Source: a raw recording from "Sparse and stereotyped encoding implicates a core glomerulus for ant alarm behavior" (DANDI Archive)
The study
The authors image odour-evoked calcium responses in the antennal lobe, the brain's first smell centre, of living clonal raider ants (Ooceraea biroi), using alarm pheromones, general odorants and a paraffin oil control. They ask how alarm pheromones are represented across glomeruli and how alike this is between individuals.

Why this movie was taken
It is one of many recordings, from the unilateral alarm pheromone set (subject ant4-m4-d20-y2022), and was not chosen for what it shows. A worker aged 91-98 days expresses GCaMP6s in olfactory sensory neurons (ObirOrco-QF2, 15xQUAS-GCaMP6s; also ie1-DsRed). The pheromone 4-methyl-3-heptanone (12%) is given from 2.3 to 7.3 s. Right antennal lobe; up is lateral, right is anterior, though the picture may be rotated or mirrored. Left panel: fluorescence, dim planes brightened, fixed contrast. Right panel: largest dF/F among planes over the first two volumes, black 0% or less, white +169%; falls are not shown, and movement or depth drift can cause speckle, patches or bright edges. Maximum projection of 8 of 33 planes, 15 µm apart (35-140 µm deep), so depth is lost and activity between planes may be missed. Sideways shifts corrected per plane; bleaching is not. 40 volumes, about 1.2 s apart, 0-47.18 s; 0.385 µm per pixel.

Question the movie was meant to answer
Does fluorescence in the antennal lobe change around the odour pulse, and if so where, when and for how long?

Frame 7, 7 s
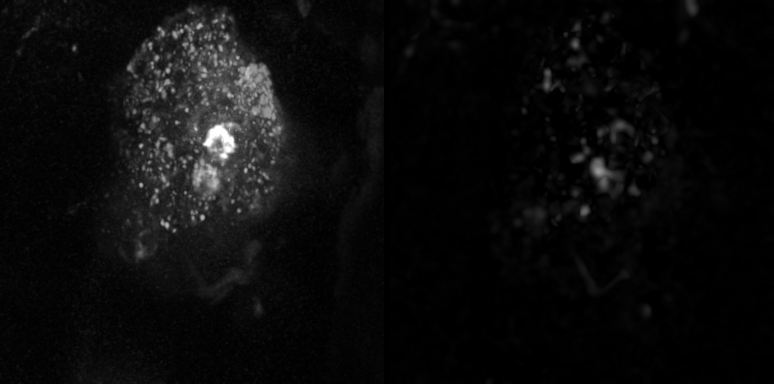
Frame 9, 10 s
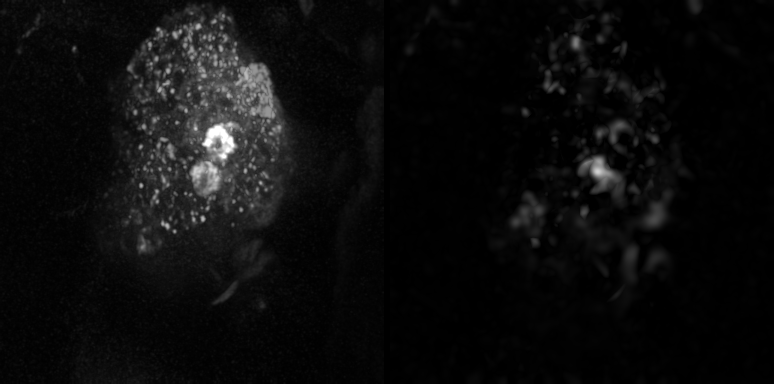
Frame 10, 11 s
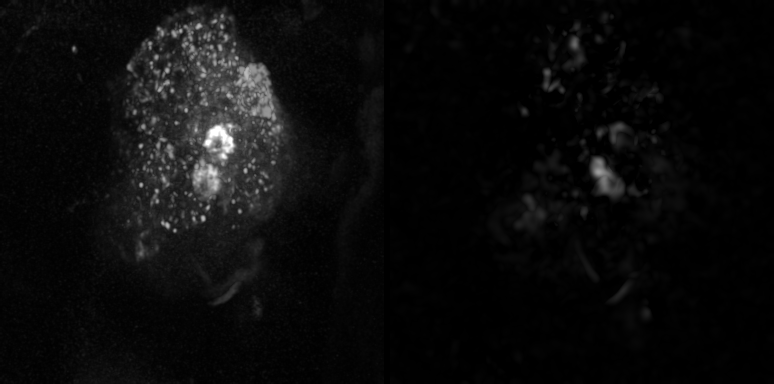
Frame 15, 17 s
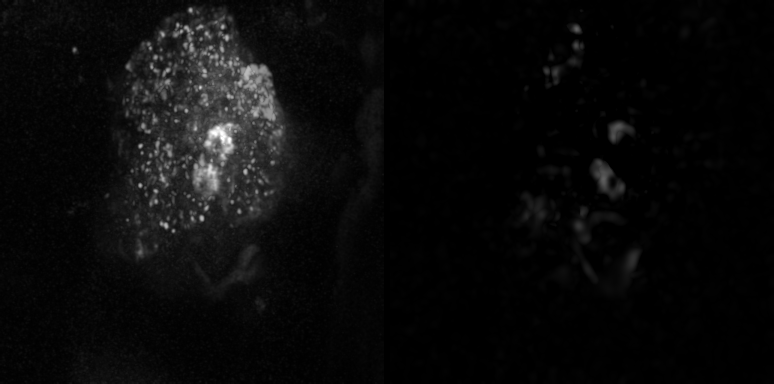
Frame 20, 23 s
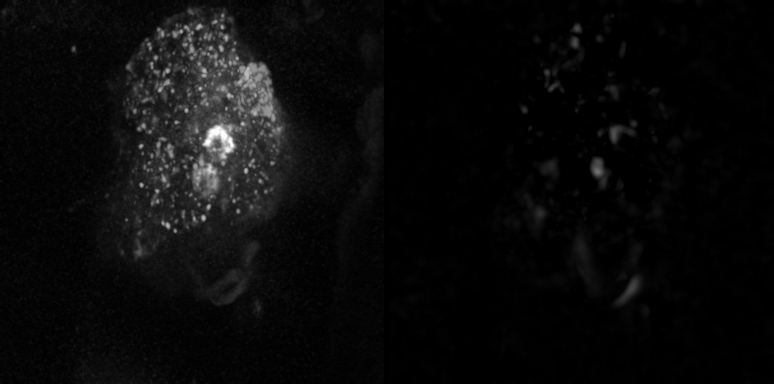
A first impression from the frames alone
One glomerulus seems to respond unevenly: the ring-facing side gains first, most and longest. Seen: the dF/F gain starts on the ring-facing side by 7 s, spreads across the glomerulus at 10 to 12 s, then shrinks back to a compact ring-facing patch by 19 to 23 s while the flank falls to a few per cent. The order of appearance and loss is roughly mirrored. Known: axons sharing a receptor usually fill a glomerulus, so fairly uniform filling is the simple expectation. Inference: the glomerulus may contain sub-compartments with different axon density or presynaptic inhibition, or two small glomeruli may overlap in projection. A tilted slice through a moving glomerulus could also give a one-sided gain, so the spatial claim is weaker than the claim that calcium rose.

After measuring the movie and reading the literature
One-sided odour response, perhaps two overlapping glomeruli
In two of two recordings of one ant given the stronger alarm-pheromone dose, one side of a round odour-processing unit brightened strongly and the rest hardly did, but because depths are merged in these movies we cannot tell whether the unit itself is divided or a neighbour lies over it.

The decisive test cannot be run here: these movies merge 8 of 33 planes, so I cannot say at which depth the signal lies. What can be said is limited to one ant.

In 2 of 2 recordings at 12 % of that ant, part of a dim glomerulus brightens after the pheromone while the rest does not. In the main movie the core climbs from frame 5 to about 120 % at 8-10 s and has mostly faded by about 28 s. In the repeat the ring-facing side reaches up to 154 % while the left flank stays at 5-12 %. When volumes with similar tissue position are compared, the core still gains 43-61 % in raw brightness; the flank changes by -11 to +3 % and the opposite side by -6 to +8 %. So the uneven gain is unlikely to be motion alone, though I chose those volumes partly by the glomerulus's own shape.

The first reader's sequence, ring-side first, then spread, then mirrored retreat, fails. Flank and opposite side brighten at frame 3, about pulse onset and before the core, then flicker as the glomerulus changes shape. I infer depth wobble, although an independent tissue index explains only part of it (r about 0.47) and also follows the core. The responding part is also better described as core plus lower-right than as the ring-facing side.

Why one side? An overlapping neighbour is my best guess (about 50 %). In the repeat the signal crosses the dark valley between glomerulus and ring, and fresh fluorescence fills that gap. Against this, 90 % or more of the main movie's patch lies inside the outline at moderate thresholds. A difference between the two display panels first looked like strong evidence for a second depth, but it varies so widely among other hot patches that it cannot decide. A true sub-compartment stays possible (20-25 %); a tilted slice, less so.

Other limits: one of the repeat's two baseline volumes moved; the 3 % recording was disturbed before any response; the glomerulus was not matched in 3 other ants; no paraffin control was available.

The source paper was not readable. The group's later paper reports one value per glomerulus in the passages read. Microdomains within a glomerulus are known in mice, and different activity patterns in Xenopus. Only an ant example would be new, and this movie does not establish one. Following each plane of the two 12 % recordings would settle it.

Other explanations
1. Real sub-compartment or mixed axons in one glomerulus, about 25 %. For: one-sidedness repeats (2 of 2), flank flat in both tissue states, main patch mostly inside the outline. Against: in the repeat, response continues across the valley and outside the outline; spread sequence absent. Needs single planes and anatomy: not run.
2. Uniform response seen through a tilted or moving slice, about 13 %. For: shape changes, 8 of 33 planes. Against: flank does not change in state-matched volumes, and stays at 5-12 % in the repeat.
3. Pure motion, about 5 %. For: flank flicker from pulse onset; core and ring-side also co-vary with the tissue index; repeat baseline moved. Against: delayed, sustained core gain in both movies; survives state matching.
4. Something else, including damping, smoothing and baseline dilation in the right panel, about 7 %.

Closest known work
Nearest opened: PMC6265328 (passages): mouse glomeruli with spatial microdomains of distinct odour responses, seen by two-photon imaging and in two depths; 4.8 % of active glomeruli in OMP+/- and 24.7 % in OMP-/- mice, explained by co-innervation by different receptors. Same: part of one glomerulus responds. Differs: mouse, 32 odorants, separate planes. PMC8270923 (passages): different presynaptic activity patterns within single Xenopus glomeruli, fast 4D imaging. PMC11265976 (passages): same ant, group and odour; per-glomerulus values. Abstract openings only: PMC2841603 (Camponotus glomerular imaging). What would be left as new is only the ant example, and that is not established.

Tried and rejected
Sideways shift: under 1 px except the jump at frames 36-37. Saturation: none in the patch, partial in the ring. Panel mismatch as proof of a different plane: rejected after testing all hot patches. Outline from a check: rejected, mask-limited; replaced by a watershed (a check failed on syntax). Similarity to baseline volumes as depth index: |r| up to 0.33, uninformative. Three-component factorisation: odour component (core plus tail) against flickering crescents in main; single-frame motion in the repeat. A crescent and a hollow responder in another ant: looked at, but not matched to this glomerulus, so not used. Gamma inversion of the left panel is approximate.

